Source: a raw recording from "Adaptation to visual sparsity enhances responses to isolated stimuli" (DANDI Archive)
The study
The authors image genetically targeted neurons of the motion-vision pathways in the optic lobe of living, head-fixed fruit flies by two-photon microscopy, while the fly views light and dark patterns. They ask how these neurons adapt to stimulus sparsity, that is, whether contrast changes are rare and isolated or dense.

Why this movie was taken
It is one of many recordings across cell types and flies, not chosen for what it shows. Tm3 neurons (ON-pathway medulla cells) of a female, 2-7 days old, express GCaMP6f (brighter = more calcium). One optic-lobe plane. Top: fluorescence, background-subtracted, fixed contrast. Bottom: difference from each pixel's median in the clip (grey none, white brighter, black dimmer). First minute (0-59.69 s) of 15 min; 195 frames, each averaging 4 raw frames, about 0.31 s apart at the stated 13 frames/s (the file also carries a conflicting rate of 3). Stimulus identity and times, and scale, are not recorded. Large alignment jumps were undone in 312 of 780 raw frames; remaining whole-image jumps are not neural activity, and paired black and white edges may be tissue motion. Speckle is photon noise; faint stripes may be stray stimulus light. No bleaching correction.

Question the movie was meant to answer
Does calcium in Tm3 neurons change during visual stimulation, and if so where and when in the plane?

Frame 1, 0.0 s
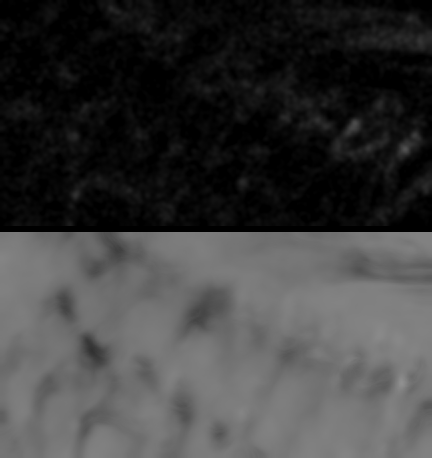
Tm3 neurons are columnar cells repeated across the fly's visual map. Each has a cell body in the medulla cortex, branches in several medulla layers and an axon that continues to the lobula. Other work shows that photoreceptors signal through lamina cells, notably L1, whose glutamate inhibits its targets, with GABA also helping to shape the ON response (PMC6845231). A brightening reduces L1 release, so Tm3 depolarises, calcium enters and the cell releases acetylcholine, onto T4 motion detectors among others (PMC5413067). GCaMP6f follows that calcium with a lag of tenths of a second, so it reports activity rather than voltage directly. The experiment asks whether these responses depend on how rare or dense contrast changes are.

Tm3 processes cannot yet be given a calcium level. Fluorescence is near the noise almost everywhere, apart from a few short, elongated profiles clustered in one part of the plane and a faint band nearby. The patches below their own clip median are spread across the whole plane, not only the cluster, so an unsettled focal plane at the start of imaging would explain the dimness at least as well as low calcium. Their patchy spacing fits individual columns or terminals, though I cannot assign layers from this frame.

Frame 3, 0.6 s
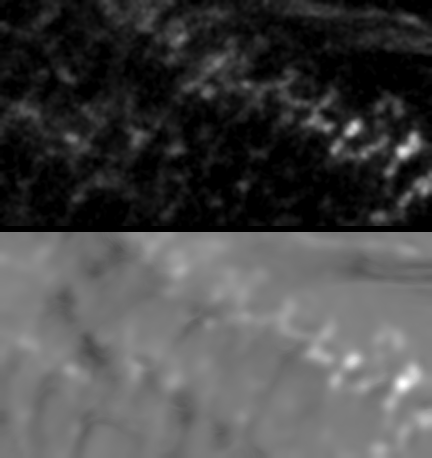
Tm3 processes brighten in the first 0.6 s, but most of this rise is shared by the whole plane, so it cannot be read as calcium entry. The brightest profiles of the row strengthen about fourfold where they already lay, and finer branches between them become visible. Processes far from the row gain as much or more, between about three- and sevenfold, which is what a settling focal plane would do.

A smaller local part may lie on top. The profile at the edge of the cluster gains most in the first half of the interval, about 2.6-fold, while its compact neighbour gains most in the second half. Neighbours that change at different moments could be receiving different inputs, and an ON stimulus or spontaneous activity could supply them, but with the whole plane still brightening this is only a guess.

Elsewhere, several patches stay below their median beside brighter spots, as expected if the tissue has not yet reached its usual plane.

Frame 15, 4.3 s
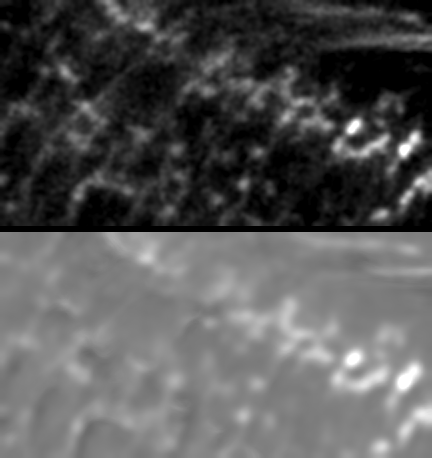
Tm3 processes in the bright row first change calcium in separate groups, then rise together. At about 0.9 s the branched processes in the middle of the row peak, more than doubling in 0.3 s, while the edge profile dims; the compact profiles follow it down by 1.2 s. By 1.8 s the middle has faded and the edge profile has recovered. Near 3.1 s one compact profile and its close neighbour brighten almost alone. After a lull at 3.7 s, the whole row jumps between 4.0 and 4.3 s, the compact and edge profiles two- to threefold, to their highest levels so far.

Different timing in neighbours that hold their positions is hard to get from a uniform illumination change, and suggests that columns receive separate local inputs. The joint rise is better explained by a light increment covering many columns at once. Distant processes gain much less, so focus is not enough, and recordings from two other flies, one of Tm3 and one of Mi1, jump at the same moment after the start, as a shared stimulus schedule would produce.

Elsewhere, the early below-median patches fade gradually while distant processes brighten steadily, so the tissue is still settling into its plane, and low calcium is not needed to explain those patches.

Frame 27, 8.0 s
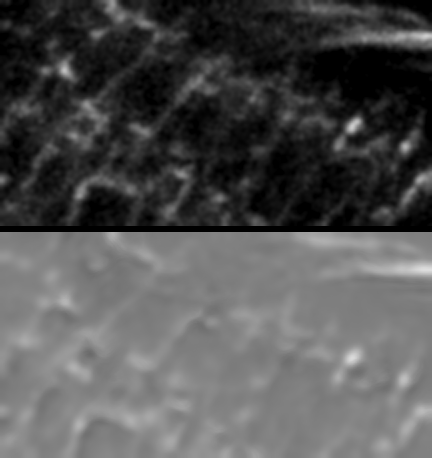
The Tm3 row goes through two shared calcium transients and then separates again. Calcium climbs a little further to a peak near 4.9 s, drops steeply within about 0.6 s, then recovers to a joint peak at 6.5-7.1 s, smaller in the compact profiles but not in the branches farther along. Falls this fast are compatible with calcium being cleared after input ends and with GCaMP6f decay. Two rises about 2 s apart could reflect repeated light increments, but two are too few to show a stimulus rhythm.

By 7.4 s the profile at the edge of the row is still bright while its compact neighbour is weak. By 8.0 s the order reverses, and the connecting branches have nearly faded. Opposite changes in neighbours again point to local column inputs.

Far from the row, processes hold much steadier and show no matching dips, which argues against both a global illumination change and a loss of focus. The tissue-edge band brightens slowly through the rises and falls alike, so it reflects continued settling of the tissue rather than the cause of the final fall.

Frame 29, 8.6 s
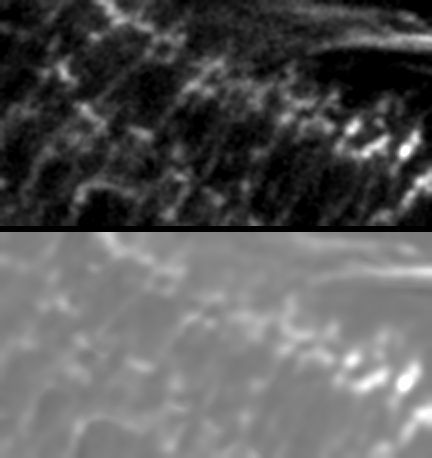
The Tm3 row enters a third shared calcium rise, and nearly all of it happens within 0.3 s. By 8.3 s the connecting branches that had almost faded are bright again and the profile at the edge of the row has more than doubled. Finer processes further along the row also brighten. The level then holds to 8.6 s, as expected if calcium entry is brief and GCaMP6f decays slowly, or if input continues.

The compact profile that was already bright rises by only about a third, because it had begun its own rise one step earlier, between 7.7 and 8.0 s, and its neighbours now catch up. A uniform gain change would have lifted all of them alike. This rise starts about 1.8 to 2.1 s after the previous one, so repeated light increments become more plausible, though still unproven.

Processes far from the row keep nearly the same brightness through this step and the tissue barely moves, so returning focus can account for little of the rise.

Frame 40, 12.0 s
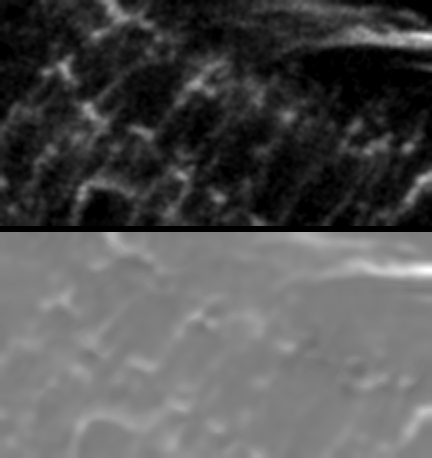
The Tm3 row completes another calcium cycle and is now rhythmic. Calcium from the third rise drains over about 1.2 s, begins to refill by 10.2 s and is at a level at least as high as before by 10.5 s, then drains again by 12.0 s, when most of the row sits near its median. The quick rise and slower fall suit brief calcium entry followed by clearance and GCaMP6f unbinding. The rises start near 4.3, 6.5, 8.3 and 10.5 s, about every 2 s. Recordings from two other flies, one of Tm3 and one of Mi1, rise at the same times, so a shared schedule of light increments is much more likely than spontaneous rhythm.

The profile at the edge of the row stays bright at 9.8 s after its neighbours have faded, as it did at 7.4 s, so that column may receive later or longer input. The thick process beside the row rises and falls with it, losing about 40% between 9.2 and 9.8 s, so it probably carries Tm3 calcium too and cannot serve as a control for illumination.

Processes far from the row stay within a few per cent and the tissue moves very little, which leaves rhythmic movement through the focal plane as a poor rival.

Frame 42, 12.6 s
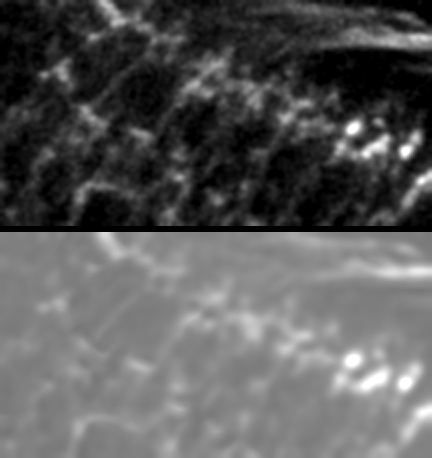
Calcium surges again along the Tm3 row, on the schedule the earlier cycles suggested. The rise starts about 2 s after the one at 10.5 s, and recordings from two other flies rise within 0.3 s of it, so a light increment driving the columns is the best explanation, although the stimulus itself is not recorded.

This time the compact profiles start together from near their medians, including pairs that were out of step earlier. Most of their increase is over by 12.3 s, with a smaller gain by 12.6 s. The weaker branches farther along the row rise more gradually, which could mean later or weaker input, or a smaller calcium change spread across fine processes.

The same profiles were faintly recognisable in place at 12.0 s, so calcium filling explains their brightening better than movement into view. The thick neighbouring process gains about 40%, which fits a Tm3 process sharing the response. Processes far from the row change little, so focus is not driving the surge.

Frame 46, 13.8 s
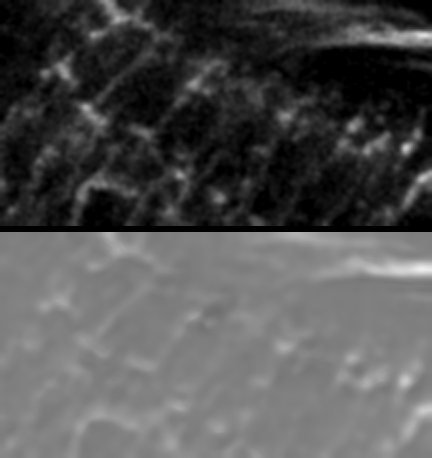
Calcium drains from the Tm3 row for the fifth time, and it does so at different times in neighbouring profiles. The level holds to about 12.9 s. The weaker branches toward the far end of the row then fade by 13.2 s, the compact profiles fall mostly between 13.2 and 13.5 s, and the edge profile drops clearly only by 13.8 s.

The edge profile also outlasted its neighbours at 7.4 and 9.8 s, so its lag now looks like a recurring property of that column. Longer input, or slower calcium clearance there, would fit. Display clipping exaggerates the delay, because part of the edge profile is at the limit of the display until 13.2 s.

The profiles keep their outlines as they dim, which favours calcium removal and GCaMP6f decay over processes leaving focus. Landmarks far from the row hold their brightness and the tissue scarcely moves. The thick neighbouring process loses about 40% with the row, as it would if it shared the calcium signal.

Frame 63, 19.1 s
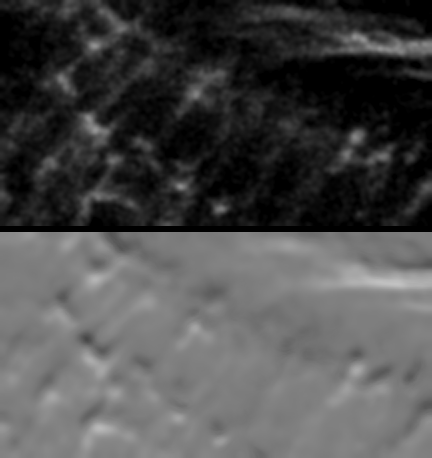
Calcium in the Tm3 row rises and falls twice more, and then the cycle stops. The rises begin near 14.5 and 16.5 s, the sixth and seventh of a train about 2 s apart. The two differ: the branches in the middle of the row fill more strongly in the first than in the second, when a compact profile leads. Columns may therefore receive different input each cycle. By 17.2 s those branches have faded while the edge profile stays bright, repeating its late decline.

By 18.2 s the whole row is dim, and the rise due at about 18.5 s does not come; at 19.1 s only a few compact profiles recover slightly. The train also ends after the seventh rise in recordings from two other flies, which points to the stimulus ending rather than to Tm3 adapting. The last two compact-profile peaks are at most modestly lower than the earlier ones.

Dark-light pairs at 19.1 s show that the image has shifted by then. The processes stay sharp, however, and the row was already dim at 18.2-18.8 s while a bright landmark far from it held its level, so loss of calcium, not loss of focus, explains most of the fall. The thick process fades with the row, as it did in earlier troughs.

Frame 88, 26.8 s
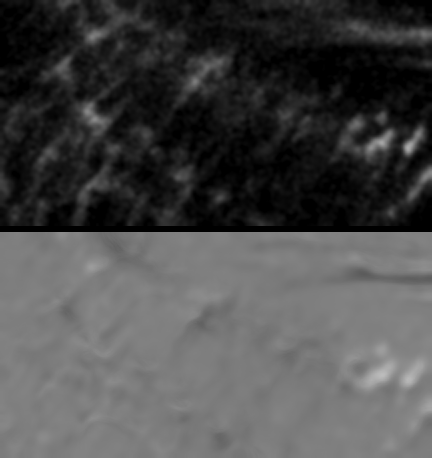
Tm3 calcium stays low for several seconds after the cycles end, then rises modestly in part of the row. From 19 to 23 s the compact profiles flicker weakly, with small rises in the compact profiles and edge pair around 22 s, but never approach their earlier peaks. The rest of the tissue lies displaced yet sharp, and landmark processes far from the row keep about two-thirds to all of their brightness while the compact profiles lose about two-thirds. The quiet spell is therefore mostly low calcium. The blur near 23 s is the image averaged over two positions as the tissue returns, not defocus.

From 23.7 s the tissue is near its usual position and the row stands out as a ring of compact profiles, with a slow rise to 26.8 s that is a fraction of the earlier surges. Over those seconds the middle branches stay low while the edge profile and its compact neighbour strengthen. The 2 s rhythm has not resumed. Weak or slowly changing input to these columns would explain this; so would spontaneous activity.

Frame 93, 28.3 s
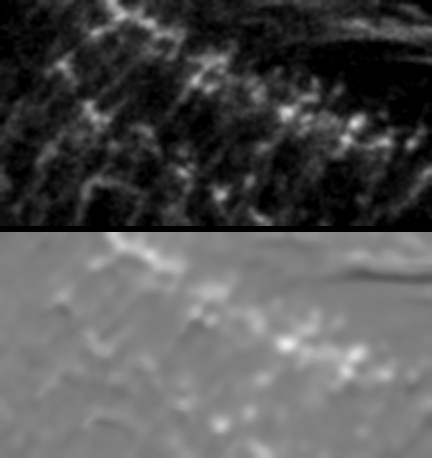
Calcium now spreads through a much longer chain of Tm3 processes, including distant branches that took part only weakly in the earlier cycles. Most compact profiles first lose signal from 26.8 to 27.1 s and stay weak, although one of them is raised again at 27.7 s. The distant branches near the tissue edge begin to brighten by 27.7 s and are strong at 28.0 s. Only then, within 0.3 s, do the branches between them and the compact profiles fill, along with a few small profiles deeper in the tissue. The edge profile, bright at 26.8 s, does not join this surge.

Because neighbouring columns view neighbouring points in space, this order could reflect a light edge or pattern crossing the visual field, or separate inputs at different places. One pass cannot decide.

The image shifts slightly early in the interval, so movement may contribute a little to the initial fall. From 28.0 to 28.3 s, however, landmarks largely hold position while the chain brightens sharply, which favours calcium entry.

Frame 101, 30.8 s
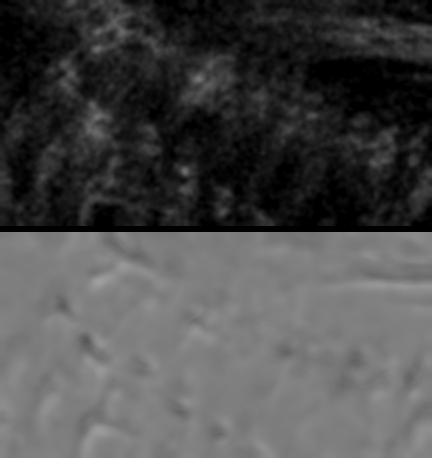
Calcium activity moves on along the Tm3 chain to the compact profiles and then the edge profile. The distant branches fade from 28.6 s as the middle branches peak at 28.9-29.2 s and the compact profiles surge, to among their highest levels so far. By 29.5 s the middle branches are already draining, while the edge profile, absent from the surge at 28.3 s, reaches its peak. With the earlier steps, the order runs from distant branches to edge column over about 1.5 s. A light edge crossing neighbouring columns' receptive fields would explain this better than slow clearance in the edge column alone, though one clear pass remains tentative. In other work each Tm3 collects input from more than one column (PMC6338461), so a passing edge should light overlapping groups, as here.

Most of the calcium signal is gone by 30.5 s, and the compact and edge profiles lose half their rise in about 0.6 s. The thick process and straight neurites remain visible and the tissue has not moved, so clearance and GCaMP6f decay dominate. The blur at 30.8 s comes from averaging two positions of the tissue as it jumps, so the further dimming in that frame says nothing about Tm3.

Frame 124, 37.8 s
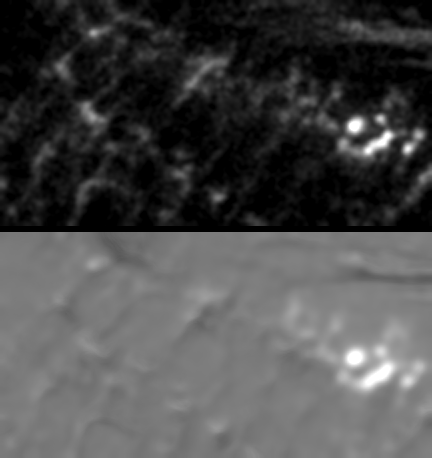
Calcium returns strongly to the Tm3 row after several seconds of weak activity. The weak activity is not silence. At 32.0 s the edge profile and its close partner are bright while the compact profiles stay low; the compact profiles rise slightly at 32.9 s, and the middle branches at about 33.8-34.5 s. These small rises step from the edge column inward over about 2 s, a slower and much fainter order than the earlier sweep, so a weaker stimulus crossing the columns is possible but uncertain. The surge then comes almost entirely between 37.5 and 37.8 s: the compact profiles jump about fourfold, the edge pair about doubles and the middle branches rise weakly.

For most of the quiet spell the tissue lies displaced, but it stays sharp, and landmark processes far from the row keep their level, so low calcium rather than position explains the dim row. The tissue is back in place by 37.5 s, before the jump, so the surge is calcium entry. Renewed ON input is a plausible trigger. The weaker response beforehand fits weaker or absent stimulation and does not demonstrate adaptation.

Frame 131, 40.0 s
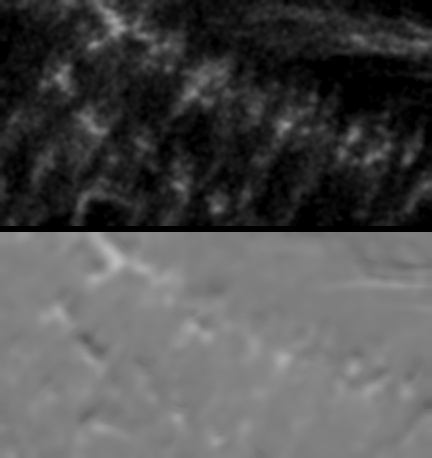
Calcium activity sweeps along the Tm3 chain again, now in the opposite order to the pass at 28.0-29.5 s. The compact profiles and edge pair are already bright at 37.8 s. The middle branches fill by 38.2-38.5 s, and the more distant branches from 38.5 s as the compact profiles begin to drain. The compact profiles and edge pair then recover to a second, smaller peak near 38.8-39.1 s, when almost the whole chain is bright. The farthest branch, near the tissue edge, goes from below its median to its brightest at 39.4 s, when the rest of the chain is fading.

A light edge crossing the columns' receptive fields in the reverse direction would explain the sweep, over a similar 1.5 s. The second rise needs more input, perhaps a following edge or a change covering many columns. The reversal weakens my idea that the edge column is inherently late: its timing probably depends on the stimulus. Spontaneous activity is a less likely source of such order.

The tissue holds its position until 39.7 s, and the thick process brightens at 38.8 s with the second rise, so it probably carries calcium too. The chain is already draining at 39.4-39.7 s, before the image shifts and blurs at 40.0 s, so calcium clearance accounts for most of the fall.

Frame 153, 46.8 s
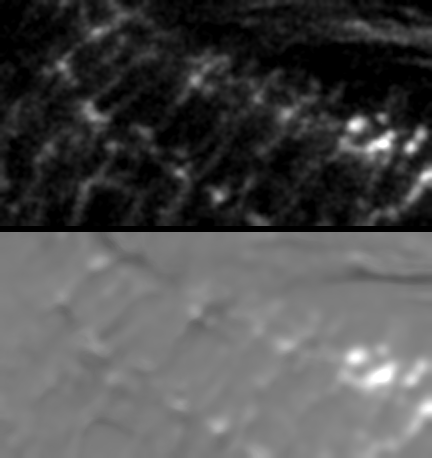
Calcium surges at the edge-column end of the Tm3 row after about six seconds of weak signal. The jump comes between 46.5 and 46.8 s, when the compact profiles go from near or below their medians to among their brightest. The edge pair rises with them, the middle branches only slightly, and the distant branches hardly at all. This resembles 37.8 s, just before calcium swept outward along the chain, so renewed ON input to these columns, perhaps the start of another pass, is plausible.

The quiet spell can be read as low calcium. The image is displaced for much of it, but it stays sharp and landmark processes far from the row keep their level; the single blurred frame at 43.4 s averages two positions. Nor was the row wholly silent: the compact profiles rise to well under half of their surge level at 42.2-43.1 s and a distant branch at 44.3 s. These are too small and brief to call a sweep.

The tissue is back in place at 46.5 s, one step before the jump, so calcium entry explains the brightening. The thick process rises with the row again, so it probably carries calcium signal and is a poor control.

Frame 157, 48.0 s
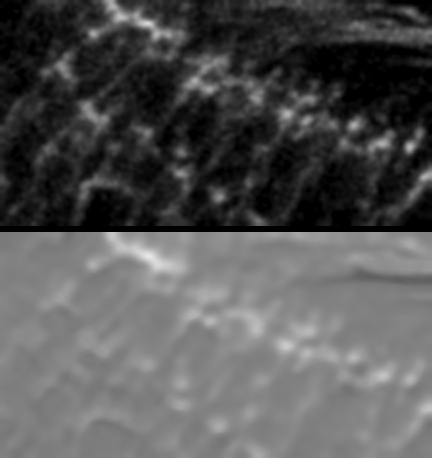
Calcium sweeps outward along the Tm3 chain a second time, repeating the order seen at 37.8-39.4 s but somewhat faster: the peak passes from the compact profiles to the farthest branch in about 0.9 s. The compact profiles and edge pair peak at 47.1 s as the middle branches fill. By 47.4 s the compact profiles are draining and the more distant branches are rising. The farthest branch, still below its median at 47.4 s, brightens at 47.7 s and is strongest at 48.0 s, when the rest of the chain is fading. The compact profiles do not rise a second time, as they did in the earlier outward pass.

The repeat, about nine seconds after the first, makes a light edge crossing neighbouring receptive fields more likely than chance spontaneous activity. The tissue holds nearly still, so movement cannot easily explain the order. This strengthens the calcium reading of the earlier sweep's last step.

Straight neurites below the active profiles become clearer at 47.4-47.7 s. I earlier treated such sharpening as a sign of position, but calcium in Tm3 axons could contribute.

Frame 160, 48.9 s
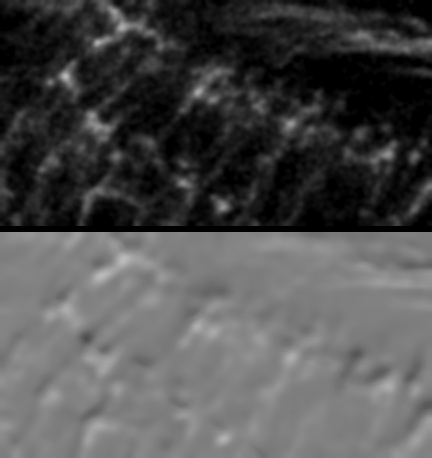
Calcium drains from the Tm3 chain as the second outward sweep ends, with no new wave behind it. The clearest evidence comes between 48.0 and 48.3 s, when landmarks hold still. The farthest branch passes its peak and begins to fade, the round compact profile dims sharply, and the middle branches weaken, as expected from calcium clearance and GCaMP6f decay once input has moved on. The round profile had already lost half its rise within about 0.6 s of its 47.1 s peak.

The edge pair and its nearest compact neighbour lose little in that step, although the sweep began at their end. Their columns may clear calcium more slowly, receive further input or simply have a brighter resting signal, so I should not have tied the edge column's timing to stimulus direction alone.

After that, the image shifts: it is partly blurred at 48.6 s and sharp but displaced at 48.9 s, with dark-light pairs at nearly every process. Those pairs are displacement, but landmark processes keep their brightness, and the compact and edge profiles continue down to near their quiet level, so the drain itself is calcium.

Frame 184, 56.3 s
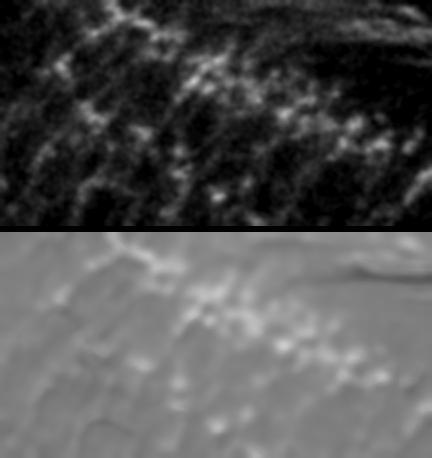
Calcium rises along almost the whole Tm3 chain, but not quite at once. The farthest branches near the tissue edge brighten first, doubling between 55.7 and 56.0 s while the middle branches and compact profiles are still near their quiet level. Within the next 0.3 s the middle branches and compact profiles fill, and by 56.3 s nearly all of the chain stands above its median. That order suggests another wave travelling from the distant end, as at 28.0-28.3 s, rather than a single increment covering all the columns.

Several small profiles deeper in the tissue also strengthen. They may be deeper arbors of the same Tm3 cells, since the type branches in several medulla layers, but I cannot trace the connections.

From 48.9 to 55.1 s the tissue was mostly displaced but sharp, and landmarks kept their level, so the weak chain signal was low calcium. It was broken only by small rises, in the edge pair near 52.0 s and the middle branches near 54.2 s. The image jumps again before 56.0 s, so return to position may add a little to the first step, but from 56.0 to 56.3 s the tissue is still and the surge is selective.

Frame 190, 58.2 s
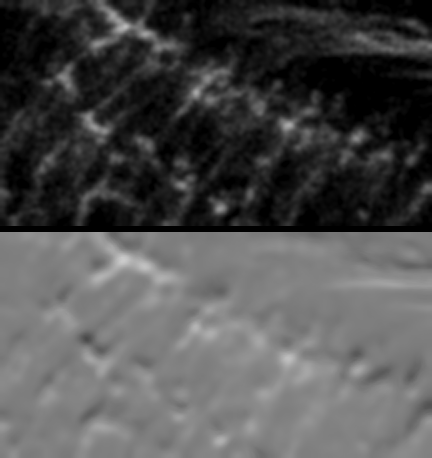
Calcium sweeps on along the Tm3 chain from the distant branches toward the edge column, the order seen at 28.0-29.5 s. By 56.6 s the middle branches peak and the compact profiles surge to among their highest levels while the distant branches fade. The edge pair builds more gradually and is strongest near 57.2 s, as the round compact profile drains. From the farthest branch to the edge pair the peak takes about 1.2 s. A light edge crossing neighbouring receptive fields best explains this. Sweeps now recur about every nine seconds, twice in each direction, which favours a stimulus over spontaneous activity.

The thick process beside the row also brightens late, at 57.2 s, with the edge pair and while landmarks nearly hold still, so it carries calcium signal. Straight neurites below the active columns become clearer during the surge, consistent with calcium in axons.

The compact profiles lose half their rise in about 0.6 s and are low by 57.8 s, fitting clearance and GCaMP6f decay. The image is then partly blurred and, at 58.2 s, displaced but sharp. There the farthest branch is bright again while the edge pair is low, so that branch may have had further input, although the shift could contribute.

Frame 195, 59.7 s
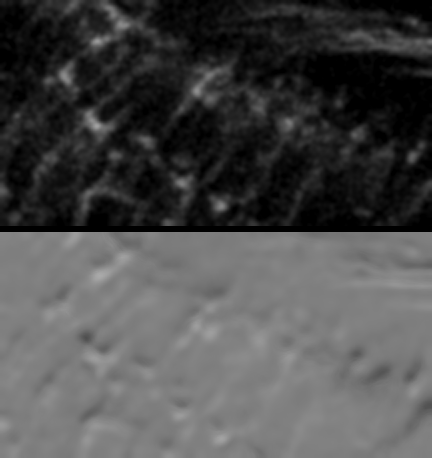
Calcium drains from the Tm3 chain, and the loss can be read despite the displacement: from 58.2 s the image stays sharp and close to one shifted position, with the same dark-light pairs throughout. The fade is ordered. The farthest branch near the tissue edge, bright at 58.2 s, loses more than half of its signal by 59.7 s. In the row, the profile nearest the distant end weakens first, its bright neighbour and the neurite below it hold until 58.5 s and then drop, and the round profile farther along holds until about 59.1 s. The edge pair is already low and changes little, and landmark and deeper profiles dim only slightly. Local calcium clearance and GCaMP6f decay behind passing input explain this better than defocus, though the input itself is inferred.

No new wave follows by 59.7 s. Over this minute Tm3 calcium clearly changes, mainly along this chain, first in shared cycles and then often in sequence, as light increments and then a moving light pattern would produce. Without stimulus times and identity, adaptation cannot be judged.

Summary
Tm3 neurons repeat column by column across the fly's visual map. In other work, light increments release them from L1 inhibition (PMC6845231); they depolarise, take in calcium and excite targets including T4. GCaMP6f reports that calcium with a lag.

Here, calcium changed mostly along one chain of processes. The first seconds cannot be read as low calcium, because the whole plane was dim and still settling. From 4.3 s the chain rose and fell together seven times, with rises starting near 4.3, 6.5, 8.3, 10.5, 12.3, 14.5 and 16.6 s, about every 2 s, and then stopped. After a quiet spell, calcium travelled along the chain in about 1-1.5 s: toward the edge column at 28.0-29.5 s, away from it at 37.8-39.4 and 46.8-48.0 s, and toward it again at 56.0-57.2 s. The first outward sweep carried a second rise of the compact profiles near 39 s. Compact profiles lost half of most surges in about 0.6 s. Full-field increments followed by light patterns crossing neighbouring receptive fields are my best explanation. The image jumped between two positions, but the processes stayed sharp and landmarks kept most of their brightness, so the quiet spells between sweeps are mainly low calcium, with only small local rises.

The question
The movie answers most of it. Tm3 calcium clearly changes, mainly in the chain of compact profiles and connecting branches, and less in deeper profiles. At 12.0 s these are near their medians; at 28.3 s the middle and distant branches are bright while the edge profile is not; at 46.8 s the compact profiles and edge pair dominate. The sequences at 28.0-29.5 and 46.8-48.0 s are the strongest evidence within this movie, because landmarks largely hold still while neighbours peak at different times. Recordings from two other flies, one of Tm3 and one of Mi1, show the same seven-rise train at the same times and later surges in the same parts of the minute. Spontaneous activity or brain movement would not align across flies, so visual drive is strongly supported; a third fly, also Tm3, does not share the schedule. Stimulus identity is missing, so the movie cannot say which pattern did what, nor test adaptation. The seventh rise is not clearly weaker than the first in every profile, and clipping hides part of the peaks.

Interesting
1. Sweeps run both ways along the same Tm3 chain, about nine seconds apart. The columns may be following edges moving in opposite directions, without direction preference of their own. I am confident of the order, less of the cause. Aligning the full recording to a stimulus log, or mapping receptive fields, would test it.

2. The early 2 s cycle gives way to isolated sweeps. Because two other flies make the same switch at the same time, a change of stimulus is the likely reason. My confidence is fairly high. The stimulus log would settle it, and recording in darkness should abolish both patterns.

3. The edge pair often stays bright after its neighbours fade (7.4, 9.8, 13.8 and 48.3 s), even when a sweep began at its end. That column may receive prolonged input or clear calcium slowly, or have a brighter resting signal; display clipping exaggerates the early cases. My confidence is low. Brief flashes confined to single columns, with decay compared across them, would test this.

